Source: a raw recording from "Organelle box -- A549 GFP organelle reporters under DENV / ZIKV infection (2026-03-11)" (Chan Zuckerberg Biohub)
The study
Live A549 human lung adenocarcinoma cells, each well carrying one GFP-tagged organelle marker, were imaged in 3D every 6 hours on a spinning-disk confocal, with Dengue virus, with Zika virus or uninfected (two control wells). The collection allows organelle markers to be compared across these conditions.

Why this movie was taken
It is one field of an uninfected control well (A4), one of 17 control fields with this marker; it was not chosen for what it shows. Left panel: GFP-tagged RPL36, a ribosome marker, in grey, as a maximum projection that may not span the cells' whole depth (gamma 0.7, fixed contrast, brightest parts can saturate). Right panel: label-free phase of the same field, one plane, reconstructed from brightfield. No channel reports infection, and the archive's predicted nucleus and membrane channels are not shown. Scale 0.353 µm per pixel, each panel about 210 µm wide. Only 4 frames, at 0, 6, 12 and 18 h after the first; filming began a few hours after virus was added to the infected wells. Cells can move, divide or detach unseen between frames. Bleaching, drift and focus are not corrected. Fields of one well may overlap.

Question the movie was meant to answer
Without virus, how do the distribution and brightness of the RPL36 signal, and the cells' shape, number and position, compare across 18 h?

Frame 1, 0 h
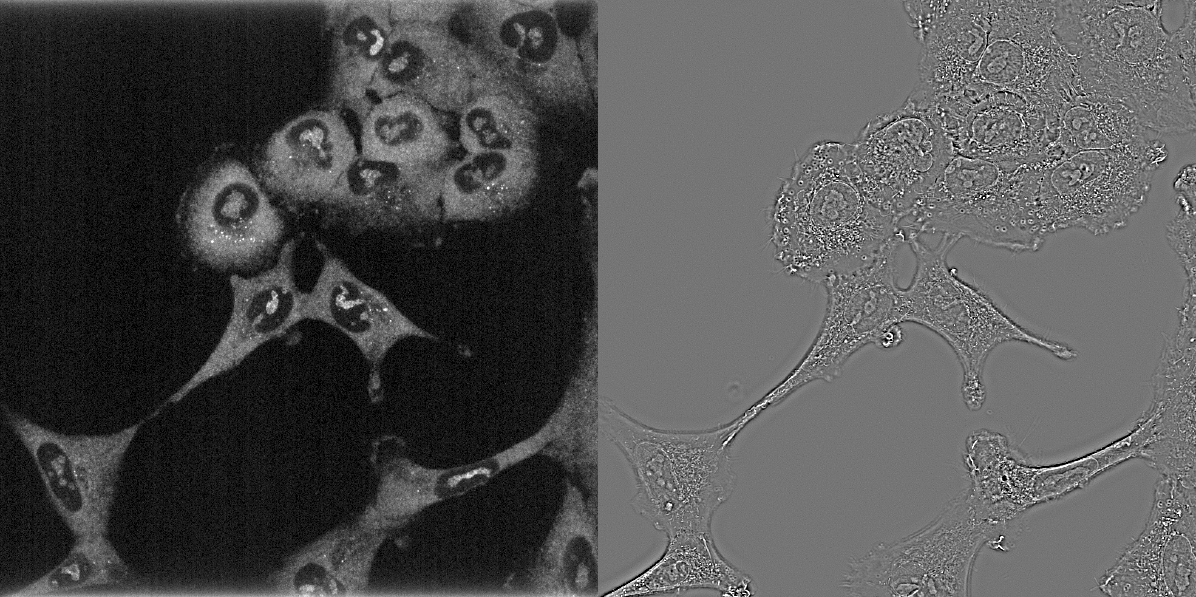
These A549 cells are probably building ribosomes steadily, and tagged RPL36 marks both ends of that pathway. RPL36 is a protein of the large (60S) subunit. It is known to be made in the cytoplasm, imported into the nucleus, assembled with ribosomal RNA in the nucleolus, then exported within pre-60S particles to join translating ribosomes. The distribution here fits that route: RPL36 fills the cytoplasm, is sparse in the nucleoplasm, and concentrates in large, lobed nucleoli, strongly in the stretched cells but only slightly above cytoplasm in several island cells. Nucleolar signal alone cannot give the rate of assembly, because in HeLa cells ribosomal proteins enter nucleoli in excess and the unassembled part is degraded in the nucleoplasm (PMC1885954). Irregular nucleoli are usual in growing tumour cells, whereas blocking rRNA synthesis typically makes nucleoli round (PMC8131322). Bright puncta beside several nuclei are probably lysosomes holding tagged protein or autofluorescent material, though aggregates are possible.

The cells adopt two shapes. Some form a cohesive epithelial island with broad, thin margins, into which the RPL36 signal fades where cytoplasm is shallow; others, in the open space, are stretched between long, tapering processes, some touching neighbours. No cell is clearly in mitosis, and the nuclei look intact.

Dengue and Zika depend on host ribosomes at the ER to translate their genomes. This uninfected field shows how much ribosome distribution, cell shape and number vary over 18 h without virus.

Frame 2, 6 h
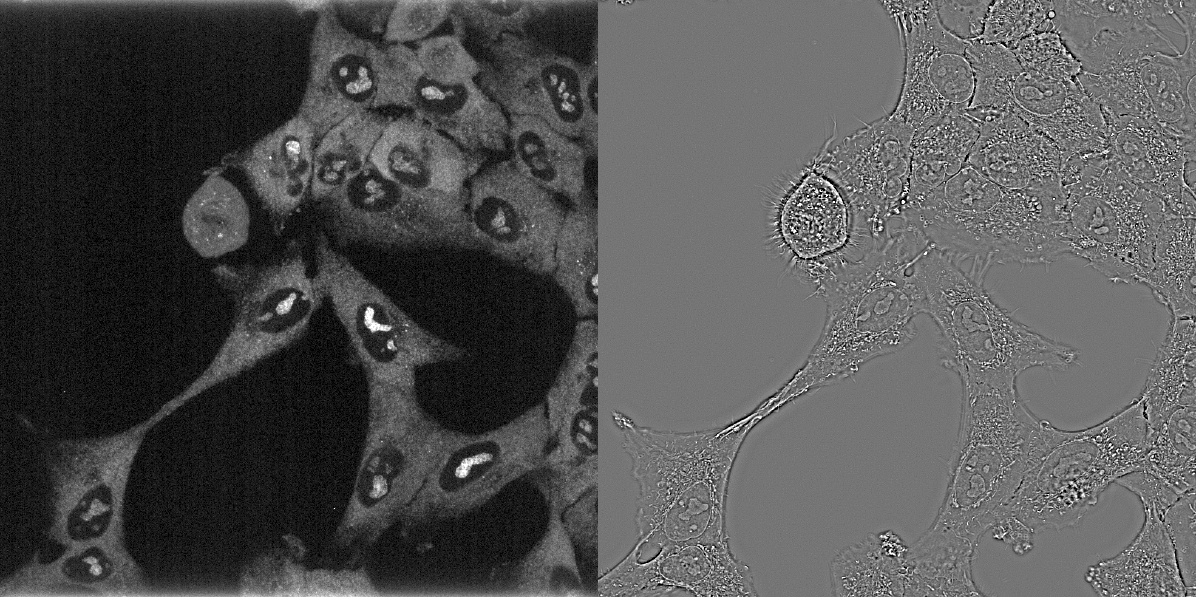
The cell at the island's outer edge is in mitosis, most likely at metaphase. It has rounded up on retraction fibres, RPL36 fills it with no nucleus or nucleoli, and an oblique band about 11 µm long at its centre is dimmer than its surroundings, as expected where a chromosome plate excludes ribosomes. Envelope breakdown and nucleolar disassembly would let the two RPL36 pools mix. A dying cell could also round up, but this one shows no blebbing or fragmentation. Two compact cells at the top of the island also lack a sharp dark nucleus and may be dividing or newly divided.

Elsewhere the cells have migrated and spread. The island has joined the cells beside it, and an elongated cell's lower process has met a cell reaching up from below, so together they bridge the gap; a faint border separates the two.

Island cytoplasm is slightly dimmer overall, unevenly from cell to cell. Nucleoli have brightened about 1.3- to 1.6-fold in three elongated cells and one island-edge cell, but not in two cells deeper in the island, so uniform bleaching cannot explain everything. More subunit assembly is possible, but so are unassembled RPL36 and a change in focus. Lobed nucleoli persist, arguing against nucleolar stress.

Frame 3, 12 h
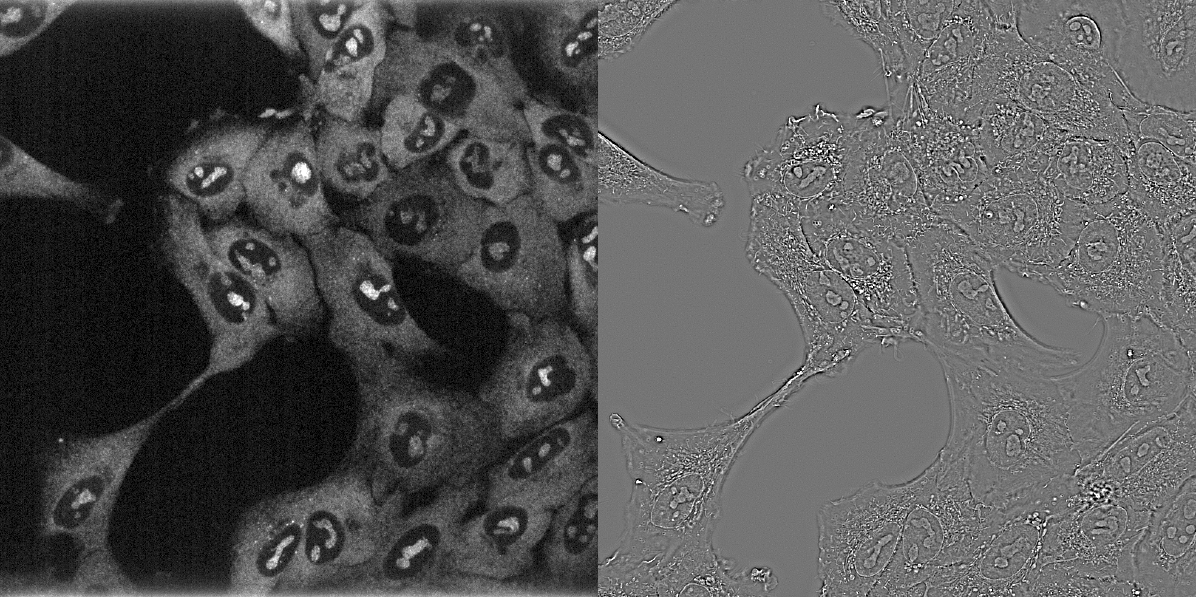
The rounded cell has probably divided and returned to interphase. It is gone from the island's edge, and where three cells stood (it, its island neighbour and the elongated cell below) there are now four, all spread, with dark nucleoplasm and bright nucleoli. That supports the mitosis reading over death: daughters would rebuild the nuclear envelope, restart rRNA synthesis and reform nucleoli, sorting RPL36 back into its compartments. The division itself fell between frames, so migration in could also explain the extra cell.

The open ground is filling through spreading and migration: cell-free area has fallen from about 44% to 30% of the field. Cells, including a pair with elongated nucleoli, have moved into the gap at the bottom, another has pushed a ruffled process in from the far side, and the enclosed gap has narrowed. The bridge cell has flattened, and its cytoplasm and nucleoli have both dimmed. Nucleoli of average brightness at 6 h now sit well below those of the cell above, so lasting low RPL36 expression is not needed; thinner cytoplasm or a change in focus could lower both together.

The cell above it keeps its lobed nucleolus in nearly the same form, so nucleolar architecture can persist for hours in interphase. No cell shows clear nucleolar rounding or death.

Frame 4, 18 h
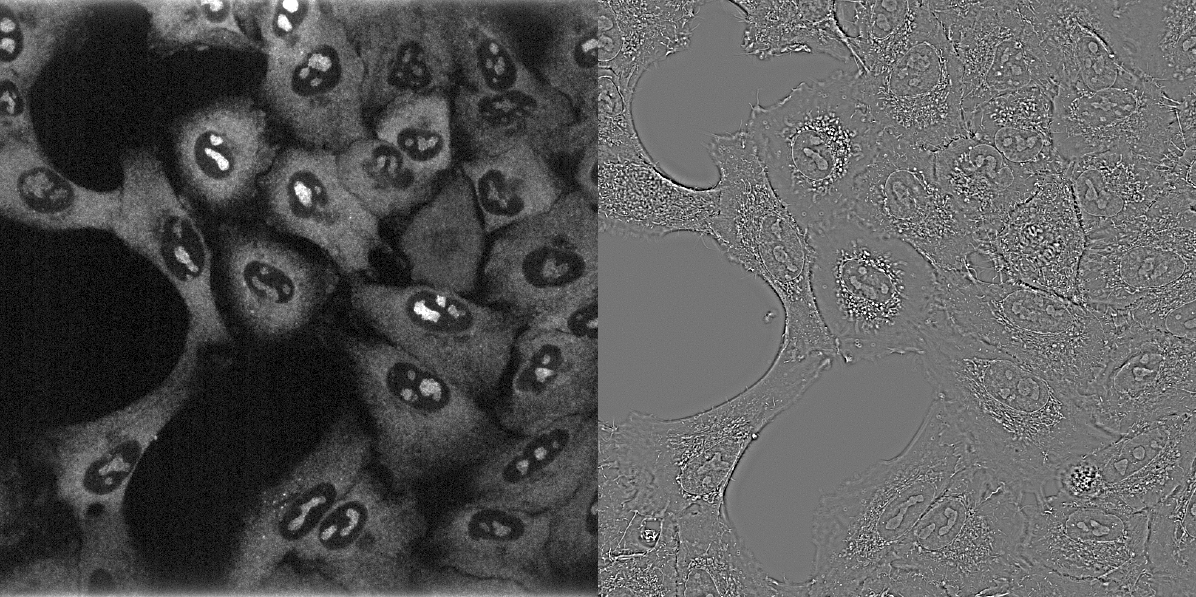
The cells keep closing the open ground, now about 17% of the field, and one island cell has probably just entered mitosis. RPL36 fills that cell almost evenly, with no sharp nuclear border or nucleoli and only a darker centre about 12 µm across, as expected if the envelope has broken down and condensed chromosomes exclude ribosomes. It appears to be the dim island cell of 12 h, so its low signal came before mitosis. It is still polygonal, so rounding would be incomplete.

Two cells at the island's edge have spread broad, thin lamellae. Their nucleolar shapes match those of the two probable daughters at 12 h, and one has much brighter nucleoli than the other, so apparent sisters can differ. Their ribosomes and granular organelles stay mostly around the nucleus, and the dark RPL36 bands beside them are shallow cytoplasm, visible in phase, not empty ground. The cell on the far side has reached the elongated edge cell, forming a new bridge. The enclosed gap is almost closed; a patch roughly 10 µm wide beside the probable mitotic cell still lacks RPL36.

The former bridge cell's nucleoli are back at their 6 h brightness, so the 12 h dimming was temporary. Without virus, nucleoli stay lobed, while RPL36 brightness varies with cell shape, mitosis and from cell to cell.

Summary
RPL36 is known to enter nucleoli, join large ribosomal subunits and leave with them for the cytoplasm. A549 cells showed the distribution expected from that route throughout: lobed nucleoli, dark nucleoplasm and filled cytoplasm. At 0 h, a cohesive island stood beside stretched cells linked by thin processes.

By 6 h, the island-edge cell had rounded on retraction fibres and RPL36 filled it except for a dim central band, probably a metaphase plate. By 12 h, that cell was gone and an extra spread interphase cell stood nearby. This fits division, although the division itself was not seen and migration could also explain it. By 18 h, the two probable daughters had spread broad lamellae, with ribosomes mostly around the nucleus.

Meanwhile, cells spread, migrated and bridged open ground, which fell from about 53% to 17% of the field; the enclosed gap was almost closed by 18 h. Another island cell had then lost its clear nucleus and nucleoli, probably on entering mitosis. No cell was clearly dying at the sampled times.

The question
Partly. Without virus, RPL36 keeps its nucleolar and cytoplasmic distribution in interphase cells in all four frames; the probable mitotic cells at 6 and 18 h are the exceptions. Cytoplasmic signal drifts down by about 17% over 18 h, and it also drifts down in another field of this well and one of the other control well. Nucleoli brighten in a subset of cells while the typical nucleolus does not; flattening, focus and bleaching prevent reading this as ribosome abundance. Visible nuclei rise from about 16 at 0 h to 23 at 6 h and about 30 at 12 and 18 h (approximate, including cells cut by the edge). Entry from outside contributes, so this is not a division rate. Cells become more spread and connected; open ground shrank similarly in the two other control fields. These few fields cannot set the control range or show any viral effect.

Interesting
1. From 6 h, nucleoli brighten about 1.3- to 1.6-fold in some tracked cells, mostly elongated ones, but not in others. Even the presumed sisters differ strongly at 18 h. Subunit assembly may differ, unassembled RPL36 may build up, since ribosomal proteins enter nucleoli in excess in HeLa cells (PMC1885954), or focus may vary. The pattern is clear, its cause uncertain. Test with full-depth stacks, nascent-rRNA labelling and a second nucleolar marker.

2. Bright cytoplasmic puncta are conspicuous at 0 h; their density roughly halves by 6 h and then changes little. They could be lysosomes holding tagged protein that clear as cells recover from handling, or autofluorescent bodies that bleach. I am fairly sure of the decline, but not of their identity. Test with a lysosome dye, untagged cells and a lysosomal inhibitor, varying light exposure.

3. At 18 h, two spread edge cells hold RPL36 and granules around the nucleus, leaving lamellae dark. Thin cytoplasm probably explains much of this; active retention of ribosomes, perhaps on ER, is possible. I am confident of the pattern only. Test by dividing RPL36 by a volume dye and co-imaging ER.

